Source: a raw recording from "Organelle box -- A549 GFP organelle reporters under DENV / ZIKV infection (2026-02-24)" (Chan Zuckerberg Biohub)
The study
Live A549 human lung adenocarcinoma cells, each well carrying one GFP-tagged organelle marker, were imaged in 3D every 6 h on a spinning-disk confocal, in two uninfected wells and in Dengue- and Zika-infected wells. The collection records organelles and label-free cell structure under these conditions.

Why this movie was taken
It is one of 9 Zika fields with this marker (well D6), not chosen for what it shows; Dengue (C6) and uninfected (A6, B6) fields share its layout and fixed contrast. Left: GFP-tagged PEX3, a peroxisome marker, as a maximum projection that may not span the cells' whole depth (gamma 0.7, reduced in size; brightest parts can saturate). Right: one plane of label-free phase reconstructed from brightfield. Scale 0.352 µm per pixel. Four frames, at 0, 6, 12 and 18 h after the first; filming began a few hours after virus was added, exact delay and dose not given. No channel reports which cells are infected. Cells can move, divide or detach unseen between frames; bleaching, drift and focus are uncorrected. Fields of one well may overlap and are not independent replicates.

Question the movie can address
Do the number, brightness or distribution of PEX3-GFP spots, or the cells' shape and density, change or stay the same over 18 h in a Zika-exposed well?

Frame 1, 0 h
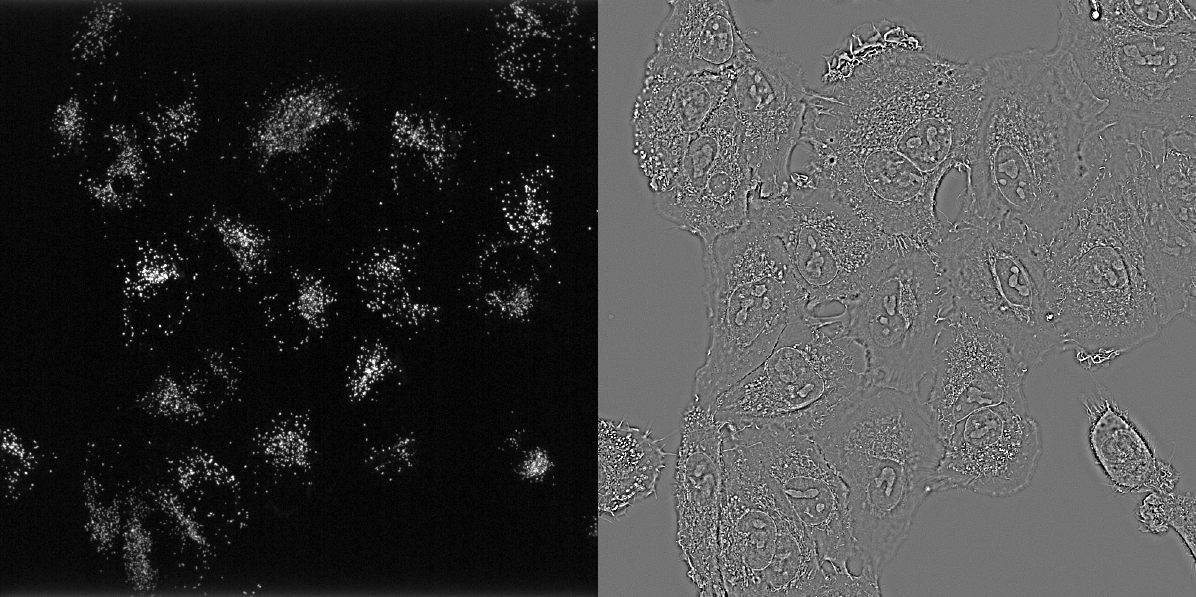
These A549 cells, lung epithelial tumour cells, carry their peroxisomes as scores to hundreds of separate PEX3-GFP spots each. PEX3 sits in the peroxisomal membrane and receives PEX19, the chaperone that delivers other membrane proteins, so it supports the organelle's formation and upkeep. Peroxisomes shorten very-long-chain fatty acids, help make ether lipids, break down hydrogen peroxide and host some MAVS, an antiviral signalling adaptor. In other work, flavivirus capsid proteins bound PEX19 and infected cells lost peroxisomes. The movie asks whether anything similar develops in this Zika-exposed well, although nothing here marks infected cells.

At this point the cells look largely healthy: most are flat and spread in a cohesive sheet, with intact nuclei and prominent nucleoli, beside open substrate they could spread into. A narrow cell with spiky, probably retraction, fibres and a small rounded body lie apart from it. Many cells gather their peroxisomes on one side of the nucleus, probably through microtubule-based positioning, while a sparser set rings the nucleus. Cells already differ: a large cell region with two nuclei close together holds a dense field of fine, dim spots, while neighbours carry fewer, brighter ones. This may reflect unequal tagged-protein levels or peroxisome size, and cannot be assigned to infection.

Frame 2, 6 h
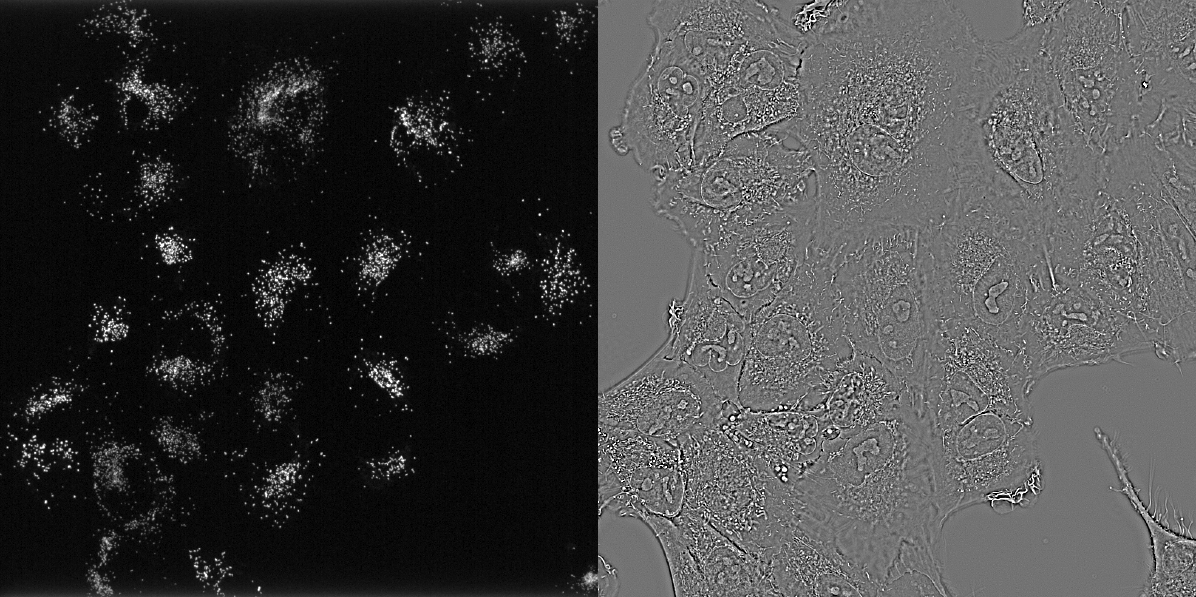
The cells keep their peroxisomes through these six hours while the sheet rearranges. PEX3-GFP still marks many discrete spots in nearly every cell, at broadly similar brightness, with no clear sign of widespread peroxisome loss. That does not rule out infection: protein import or a minority of cells could change without altering this marker much.

The large binucleate cell redistributes its peroxisomes most clearly: the one-sided field of fine spots becomes a dense band beside its nuclei, with looser spots spread around them. Its cytoplasm also looks broader and flatter, so microtubule transport and cell spreading probably both contribute. Several other cells hold compact clusters beside the nucleus, as before.

Small gaps between cells have closed and cells now occupy much of the open substrate at the sheet's lower left, through migration, spreading or unseen division. The narrow, spiky cell has left its earlier place; a long-tailed cell nearby may be the same one. Most cells remain attached, with intact nuclei, so no widespread cell death is evident.

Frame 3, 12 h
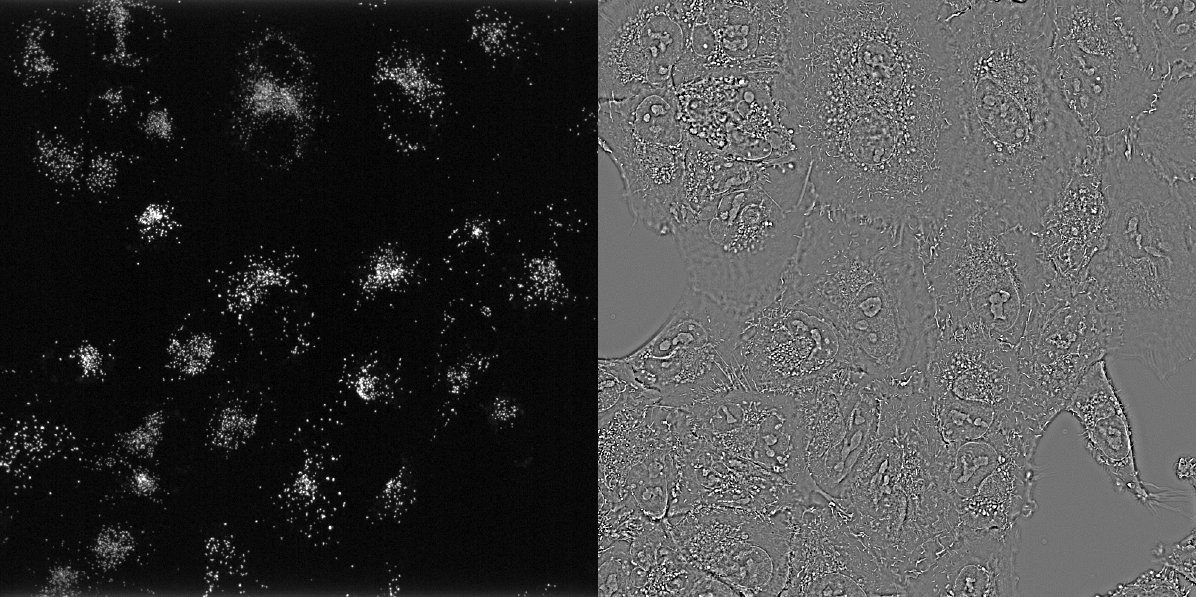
The cells still hold abundant peroxisomes at 12 h, so this field shows no general PEX3-GFP loss; what changes is where the peroxisomes sit. In the large binucleate cell the two nuclei have moved apart, from about 15 to about 26 µm between centres since 0 h, and the band has condensed into a dense patch in the space between them, with sparser spots outlining them. A microtubule-organising centre lying there would explain this, though microtubules are not labelled and the moving nuclei may reshape the cluster. A central cell keeps its crescent beside the nucleus while more spots now ring it, and a cell near the bottom begins to scatter bright spots outward from a cluster that remains. These opposite shifts argue against one uniform response.

The sheet advances on its left and closes the lower-left corner, and a narrow, tailed cell, probably the earlier loner, now touches its right edge. One upper-left cell has become crowded with rounded vesicles, and granules stand out around the binucleate cell's nuclei. These could be lipid droplets, endolysosomes or vacuoles, from infection or ordinary stress. The binucleate cell keeps its peroxisomes; only sparse spots lie among the other cell's vesicles, and the compact cluster beside them may be its own or a neighbour's.

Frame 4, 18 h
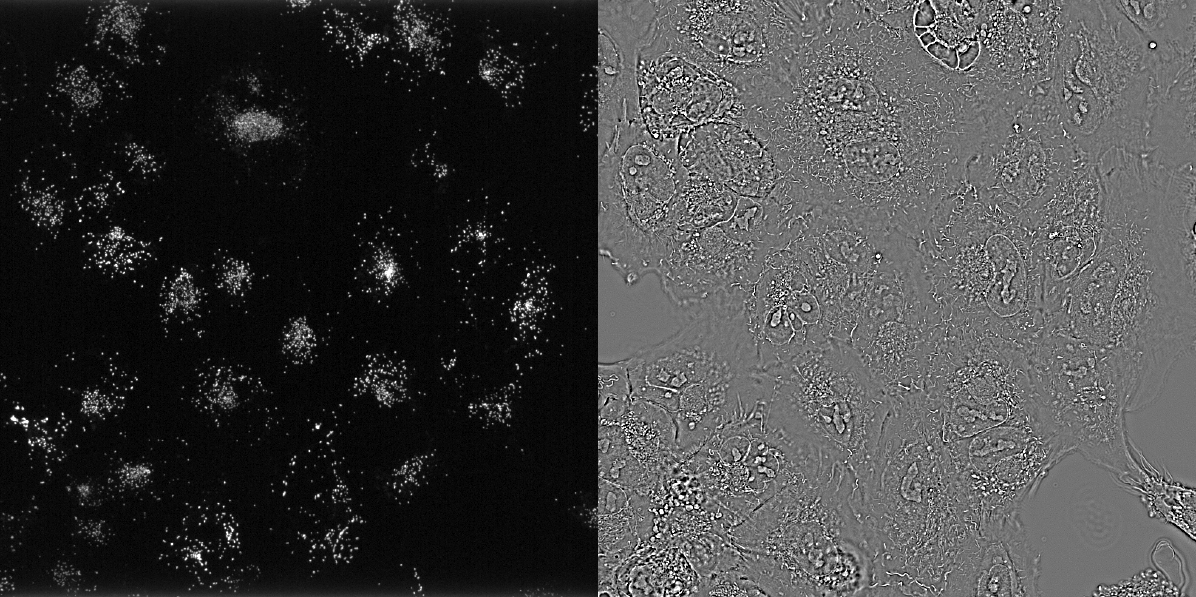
The cells still hold abundant peroxisomes at 18 h, so this field gives no sign of a general PEX3-GFP loss. The large binucleate cell continues its inward gathering: the patch between its nuclei is a tighter oval with fewer spots outside, consistent with minus-end-directed microtubule transport. Its summed signal is about a quarter lower than at 12 h; spots hidden behind one another in the projection, or real loss, could explain that. The cell near the bottom goes the other way, its cluster giving way to spots scattered around its nucleus, and a compact cluster at the sheet's left has probably loosened too. The central cell's crescent is gone; two small clusters of similar spot number now lie nearby, each beside its own nucleus, so that cell probably divided unseen.

Large, clear vacuoles, several micrometres across, crowd a cell at the top edge, with peroxisomes between and beside them. In other work Zika induced ER-derived vacuoles (PMC6971992), but stress or swollen endolysosomes could look similar. At the lower left, one cell is packed with rounded, dense vesicles and holds only small, dim peroxisome clusters. The sheet narrows the gap on its left and remains largely attached.

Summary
PEX3 sits in the peroxisomal membrane and supports the organelle's formation and upkeep, so its spots report where peroxisomes are, not whether they import proteins or function normally. At 0 h the A549 cells carry many separate peroxisomes, often gathered on one side of the nucleus, probably through microtubule transport. They keep abundant peroxisomes through 18 h, but individual cells rearrange them differently. The large binucleate cell shifts from a one-sided field at 0 h to a band at 6 h, then, as its nuclei move apart, to a patch between them at 12 h and a tighter oval at 18 h. A cell near the bottom does the reverse, beginning to scatter its cluster at 12 h and dispersing it by 18 h. A central cell's crescent is replaced at 18 h by two small clusters, each beside its own nucleus, probably after division. Meanwhile cells spread over about 77, 85, 92 and 95% of the field in the four frames, through spreading, migration or division. Vesicles crowd an upper-left cell at 12 h and a lower-left cell at 18 h, when large vacuoles also appear in a cell at the top edge, without widespread detachment.

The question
The movie answers this partly. Detected PEX3-GFP spots stay near 1,650 to 1,680 per frame at unchanged typical brightness, so no general loss is evident; crowded spots are undercounted and a minority of affected cells could be missed. Distribution changes within cells without one shared direction. Cell cover rises through 12 h and then nearly levels off. In three uninfected fields of similar starting cover, spots rise by about 57 to 74%, largely because peroxisome clusters, a rough proxy for cells, become more numerous (26 to 36 at first, 44 to 58 at 18 h). Here clusters rise only from 29 to 34, and spots per cluster overlap the uninfected range at 18 h. In two other fields of this Zika well, spots rise by 23 and 40%. Thus the difference is weaker growth in cell number, not clear peroxisome loss per cell. It may reflect infection, well differences or cells crossing the field edge, because infected cells are unmarked and only one Zika well was sampled. Published Zika-induced peroxisome loss in astrocytes was 60 to 70% at 48 h (PMC6678468), so its absence here does not contradict that work; how capsid causes loss is disputed, since a mutant unable to bind PEX19 still reduced peroxisomes in A549 cells (PMC8874546).

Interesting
1. The binucleate cell gathers its peroxisomes between its nuclei from 6 to 18 h, and the area holding half their signal falls from about 190 µm² at 0 h to 90 µm² at 18 h. They may collect around a shared microtubule-organising centre as the nuclei separate. The redistribution is clear, the cause a guess; label microtubules and pericentrin, film more often, and test dynein inhibition or nocodazole.

2. Large, clear vacuoles occupy a top-edge cell at 18 h while peroxisomes persist beside them. Another Zika field has a cell ringed by similar chambers at 18 h, and the three uninfected fields show none so extensive, although one has a small single vacuole. They could be swollen ER, endolysosomes or macropinosomes, from infection or stress. The vacuoles are clear, their identity is not, and a few cells cannot establish a Zika effect; co-label ER, LAMP1 and viral envelope or NS3, and count them across all fields.

3. A cell near the bottom disperses its peroxisomes as bright, separate spots, their spread about the cluster centre roughly doubling from 8 to 17 µm between 6 and 18 h, while the binucleate cell's fine, dim ones contract. Cells in one field thus move peroxisomes in opposite directions. This may reflect microtubule organisation, motor balance or cell-cycle stage. The movement is clear if this is one cell throughout, and brightness may reflect tag level rather than size; track single cells at shorter intervals with microtubule and cell-cycle markers.

